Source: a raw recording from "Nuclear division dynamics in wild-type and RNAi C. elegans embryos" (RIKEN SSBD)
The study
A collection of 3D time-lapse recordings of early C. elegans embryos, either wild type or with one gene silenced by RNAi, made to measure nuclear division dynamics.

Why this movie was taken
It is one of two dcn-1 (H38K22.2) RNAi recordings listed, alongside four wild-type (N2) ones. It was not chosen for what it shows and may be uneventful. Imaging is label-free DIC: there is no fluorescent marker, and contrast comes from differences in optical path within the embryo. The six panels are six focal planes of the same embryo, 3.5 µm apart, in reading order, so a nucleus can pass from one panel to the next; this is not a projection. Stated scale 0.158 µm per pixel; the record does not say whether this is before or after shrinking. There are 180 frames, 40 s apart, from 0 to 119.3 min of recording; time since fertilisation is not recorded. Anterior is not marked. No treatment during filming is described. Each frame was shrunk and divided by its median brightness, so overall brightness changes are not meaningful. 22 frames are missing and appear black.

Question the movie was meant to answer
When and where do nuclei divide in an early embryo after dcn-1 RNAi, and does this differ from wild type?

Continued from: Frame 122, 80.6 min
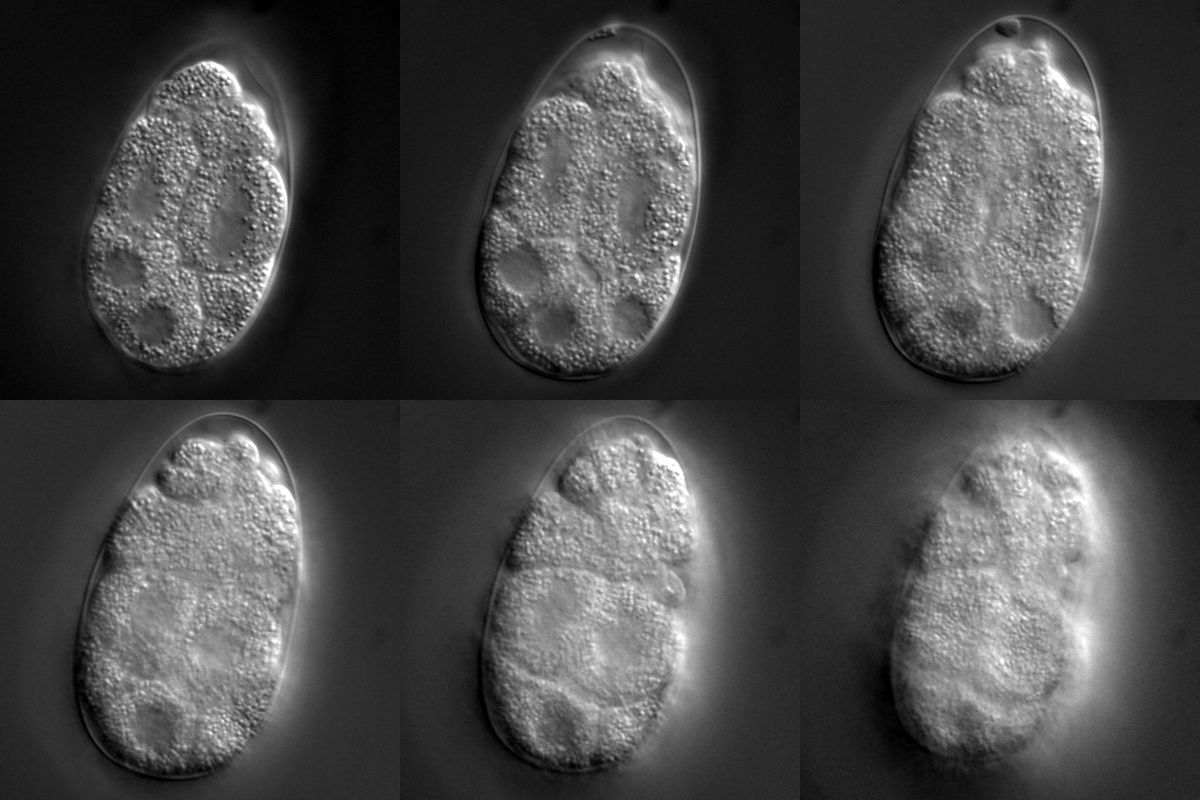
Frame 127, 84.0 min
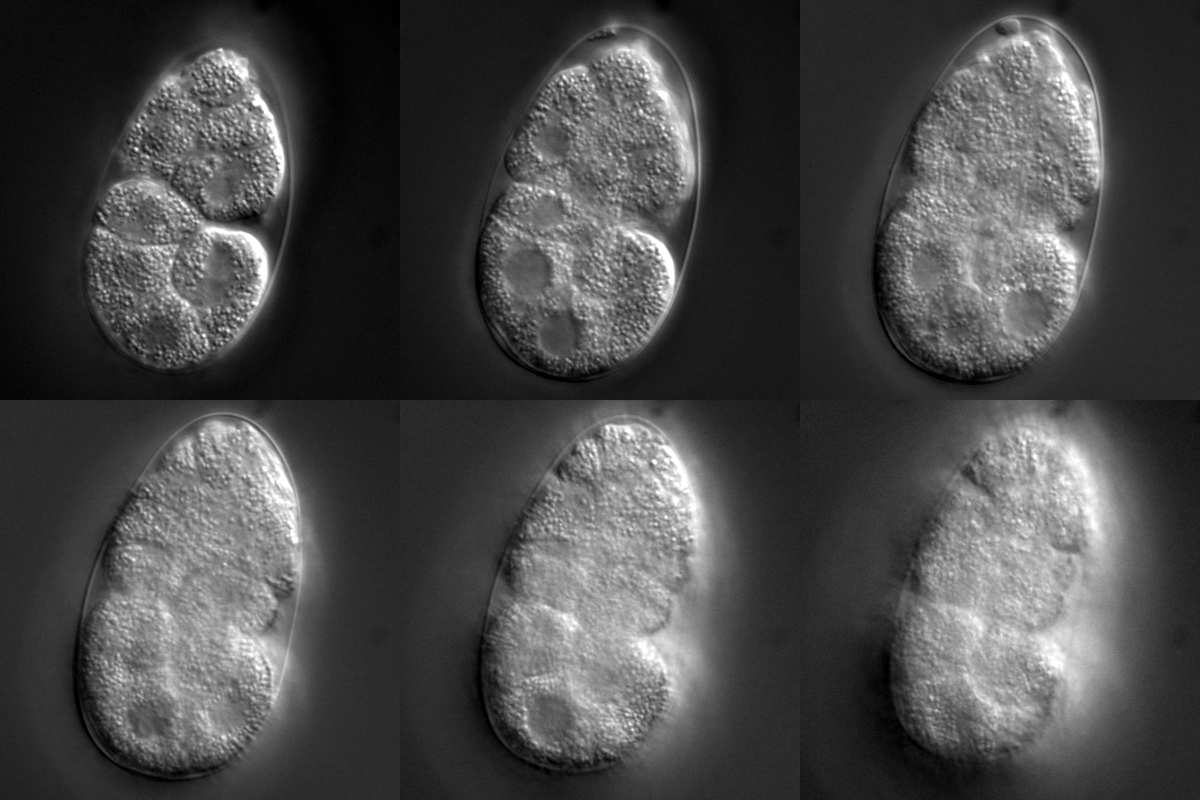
Both shallow anterior cells complete mitosis and cleave across the embryo's long axis, confirming that their spindles were nearly parallel and longitudinal. The flank furrow starts around 81.3 min and cuts a deep cleft by 82.6 min. Small nuclei are recognisable in the left daughters by about 83.3–84.0 min, while smooth areas in the right daughters probably mark re-forming nuclei. Nuclear number therefore rises from eight to probably ten.

The deep pair has lost its discs by 82.0 min, and its single rounded compartment is crossed by new clefts and curved boundaries by 84.0 min. It probably divided almost synchronously, which would give twelve nuclei, but the deep daughters are not clearly resolved.

All four posterior nuclei stay intact and shift deeper as the new posterior daughters round up above them, so the anterior-first order persists. The wall between the shallow anterior daughters weakens after cleavage, suggesting tilt or renewed incomplete separation. Most tip lobes flatten into the anterior mass, further weakening the idea that they were isolated fragments.

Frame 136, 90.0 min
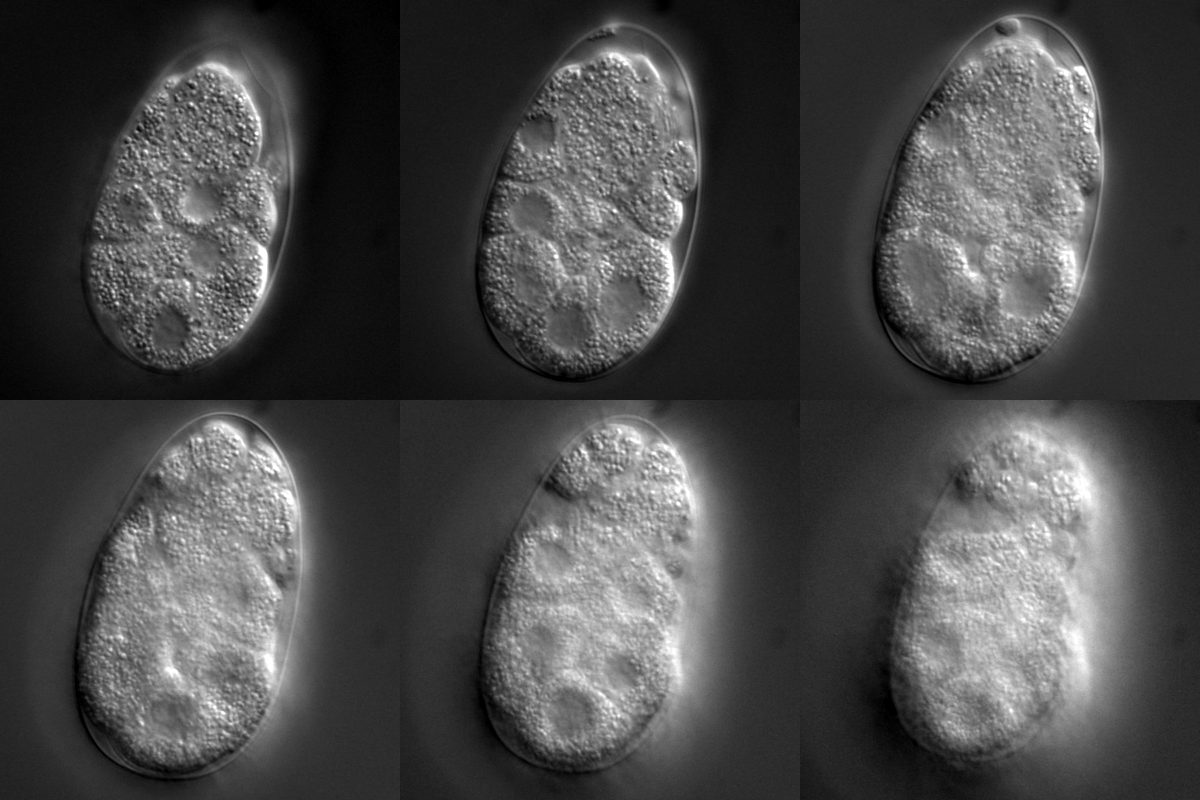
The left posterior cell now probably enters mitosis while its three posterior neighbours stay in interphase, so the earlier paired synchrony has loosened. Its nucleus is a crisp disc until about 86 min, blurs by 88.0 min and by 89.3–90.0 min gives way to a broader granule-poor area extending into the third plane. That fits envelope breakdown better than a drift in depth. This comes about nine minutes after the shallow anterior pair, so the anterior-first order persists.

The deep pair's division is now better supported: several smooth nuclear areas emerge in the fifth plane after 86 min, making about twelve nuclei likely before this new mitosis.

The shallow anterior daughters enlarge their nuclei and flatten together, closing most of the deep cleft between them by about 88 min, as expected when mitotic cortical tension falls and adhesion spreads. Meanwhile the shallow anterior cortex smooths into a dome, but compact lobes sharpen at the deep anterior tip. No nucleus is visible in them, so actomyosin contraction there again appears independent of a local spindle.

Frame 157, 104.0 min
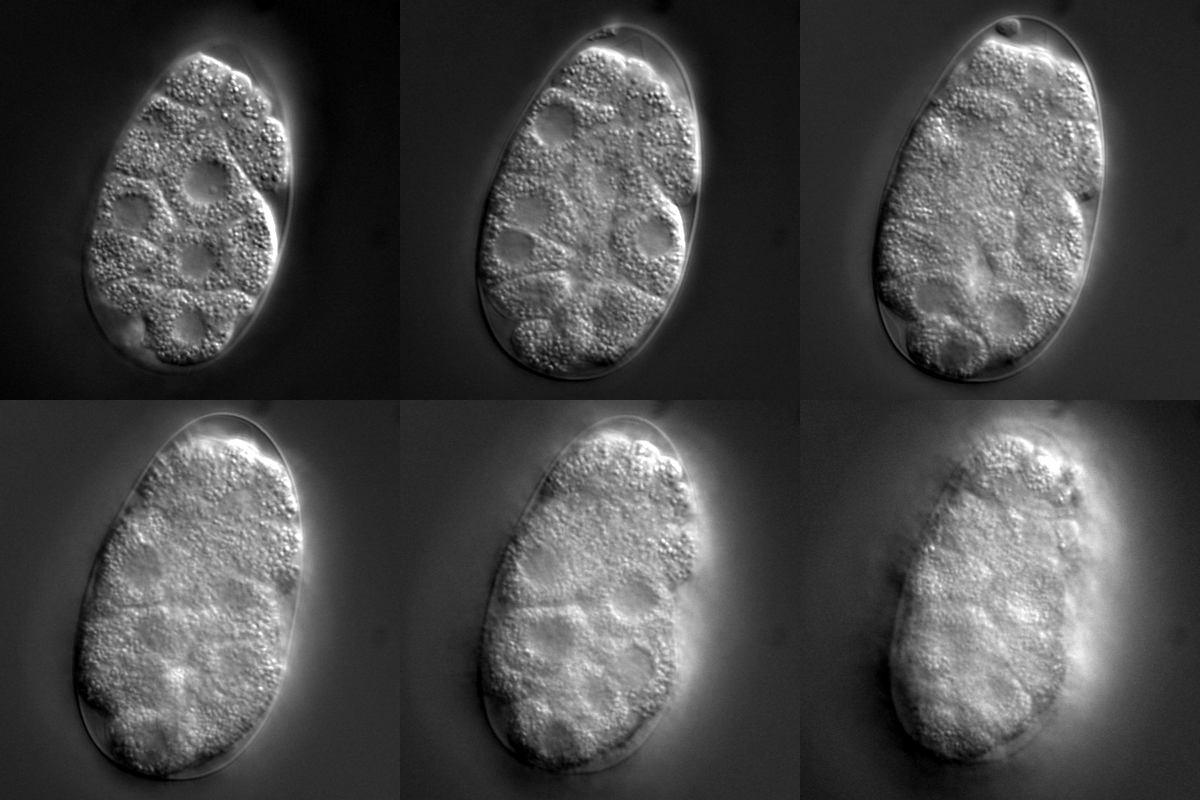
The posterior group finishes its round of mitosis as a staggered sequence, while the recognisable anterior nuclei stay in interphase. The left cell cleaves by 92.0 min. The right cell's nucleus is diffuse by then, its spindle zone lies along the long axis at 92.7 min, and its daughters' nuclei are recognisable by 94.7–96.0 min. The deep cell loses its nucleus by 96 min and furrows at 96.7 min. The pole cell is last: its large nucleus turns diffuse by 98.0 min, and smaller nuclei occupy its place from 99.3 min. The total is probably sixteen, although a few deep discs are hard to separate. The spread, about nine minutes among cells that once divided in pairs, suggests that their clocks have diverged, through inherited differences or cell size.

By 101.3 min a small rounded cell with its own nucleus bulges at the pole. Its position beneath the pole cell's remaining nucleus suggests it is that cell's smaller daughter. Unequal division could be residual P-lineage polarity, but crowding is an alternative.

An arched wall crosses the embryo by 94 min. It probably joins the left and right cleavage planes, so it parts their anterior from their posterior daughters and does not by itself isolate the pole cell. Faint walls beside the pole nucleus at 91–93 min and clear ones by 96 min weaken my 75.3 min suggestion of fusion. Anteriorly, the cortex splits into lobes around 99–101 min, then partly smooths without local mitosis, again separating contractility from spindle activity.

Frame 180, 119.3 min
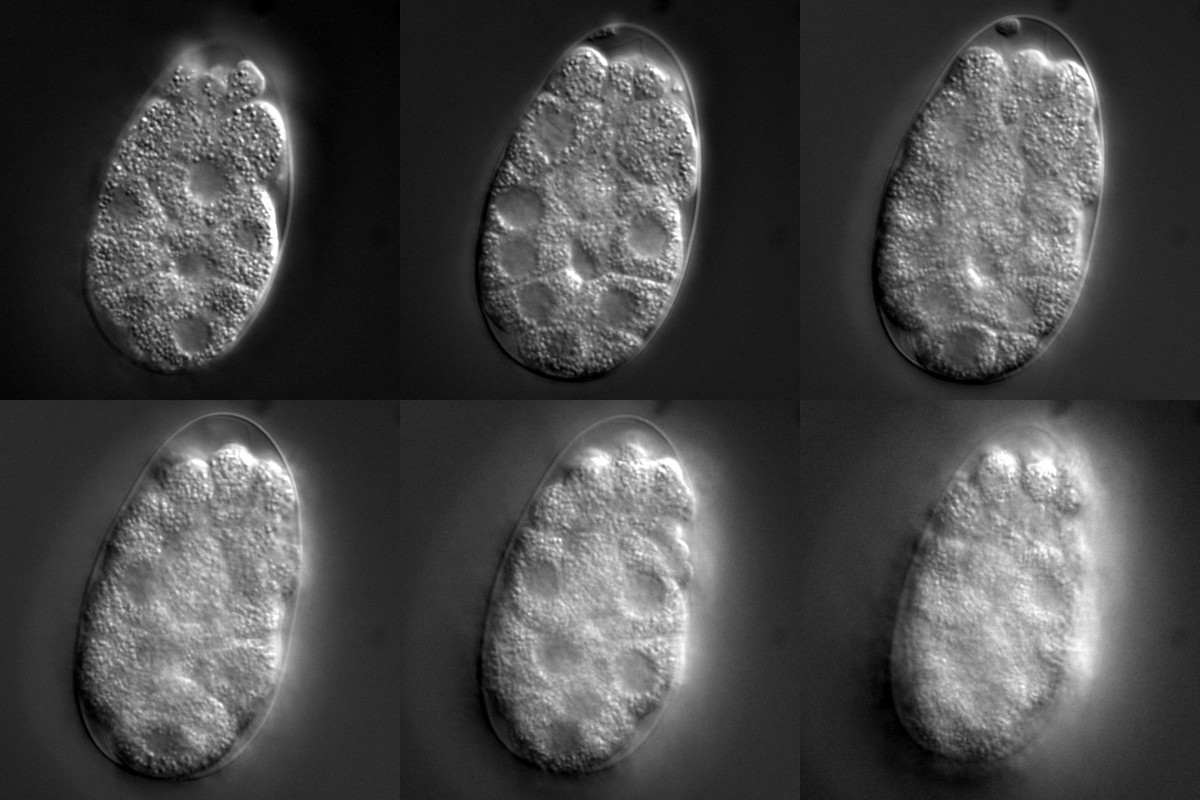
The embryo ends the recording in a long interphase: no nucleus clearly enters mitosis, and the count stays near sixteen. The anterior nuclei re-formed around 84 min, so their interphase now exceeds about 35 minutes, against about 25 in the cycle before. Later cycles lengthen in wild type too, but this embryo's second and third mitoses already came late, so a standing cell-cycle delay is probably part of the cause. A replication checkpoint, or DNA damage inherited from the abnormal divisions, could produce it, but DIC cannot tell. Some nuclei change depth, such as the left-flank one sharpening in the second plane as it fades from the first.

The small polar cell loses its rounded shape by 109.3 min and fits against its neighbours, so its bulge was at least partly post-mitotic rounding. From about 115 min a smooth, sharp-edged gap opens where several posterior cells meet, probably extracellular space resembling a small blastocoel, although a vacuole is possible.

The anterior tip steadily breaks into rounded lobes with no visible nuclei, strongest by 119.3 min. This again fits cortical contraction without a local spindle, and shows that the abnormal anterior cytoplasm was never stably organised.

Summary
A zygote normally centres its pronuclei and builds a long-axis spindle that positions one cleavage furrow. Here the pronuclei met (0 min) and their envelopes broke down around 4 min, but the spindle region went toward the presumed posterior pole and probably lay transversely. By 10 min a polar furrow had separated two nuclei, while a mid-length constriction cut off much of an anterior lobe with no visible nucleus.

Both nucleated cells entered mitosis nearly together at about 30–31 min, giving four nuclei by 36.7 min. The posterior partition then apparently regressed, leaving two nuclei in shared cytoplasm. The anterior pair divided at about 51–57 min and the posterior pair at about 61–65 min, when new furrows repartitioned the posterior cytoplasm. Anterior nuclei divided again at about 80–84 min, and posterior ones one after another at about 88–100 min, giving about sixteen before a long interphase. Throughout, nuclear cycles continued, but slowly and despite faulty cleavage, and the anterior cortex repeatedly lobed and smoothed.

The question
The movie answers this partly. It shows when and roughly where nuclei divide: first at the presumed posterior (about 4–10 min), then side by side (30–36.7 min), then anterior before posterior in two rounds (50.7–67.3 and 80–100 min). Deep sisters, the final count and exact times are less certain because planes blur and frames are missing.

Against wild-type embryos of the same collection, both place and pace differ. Wild-type zygotes build a long-axis spindle, and AB re-enters mitosis 14–15 minutes after the zygote (three embryos), with P1 about two minutes later; here the interval is about 26 minutes, with near-synchrony. The next anterior interval is about 21 minutes, against roughly 14–16 for AB's daughters. The displaced spindle with an extra anterior furrow matches embryos with persistent katanin or without ZYG-9 (PMC9799973). However, the second dcn-1 embryo cleaves along its long axis into AB and P1 and re-enters mitosis after about 16 minutes, AB first, so the defect varies and its cause in this embryo is unproven. DCN-1 loss, neddylation and microtubules were not visible.

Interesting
1. Nuclear cycles are slow from the first interphase, and later split front to back by about nine minutes. Loss of CUL-2 with LRR-1 activates the ATL-1 replication checkpoint in other work (PMC5068962), so weak neddylation could slow S phase; residual polarity or unequal nuclear-to-cytoplasmic ratio could cause the lag. Confidence in the timing is high, in the causes low. Image PCNA, PLK-1 and histone reporters, with and without atl-1 RNAi, while measuring cell volumes.

2. A failed partition does not prevent later cleavage. Posterior nuclei appear to share cytoplasm by 40.0–46.0 min, yet walls surround most of their descendants by 67.3 min. Later spindles may rescue cellularisation, including between non-sister nuclei. Confidence is moderate because tilted walls disappear in DIC. Test with membrane, tubulin and histone markers, and photoactivate a cytoplasmic dye to detect connections.

3. Anterior cytoplasm without a visible nucleus contracts repeatedly: before mitosis at first (about 25–29 min), then from soon after nuclei re-form (38 and 54.7 min) and during later interphases. That shifting phase argues against a simple cytoplasmic clock and favours unstable actomyosin tension. Confidence in contraction is high, in its driver low. Image myosin and a RhoA activity sensor, and check for hidden DNA or bridges.

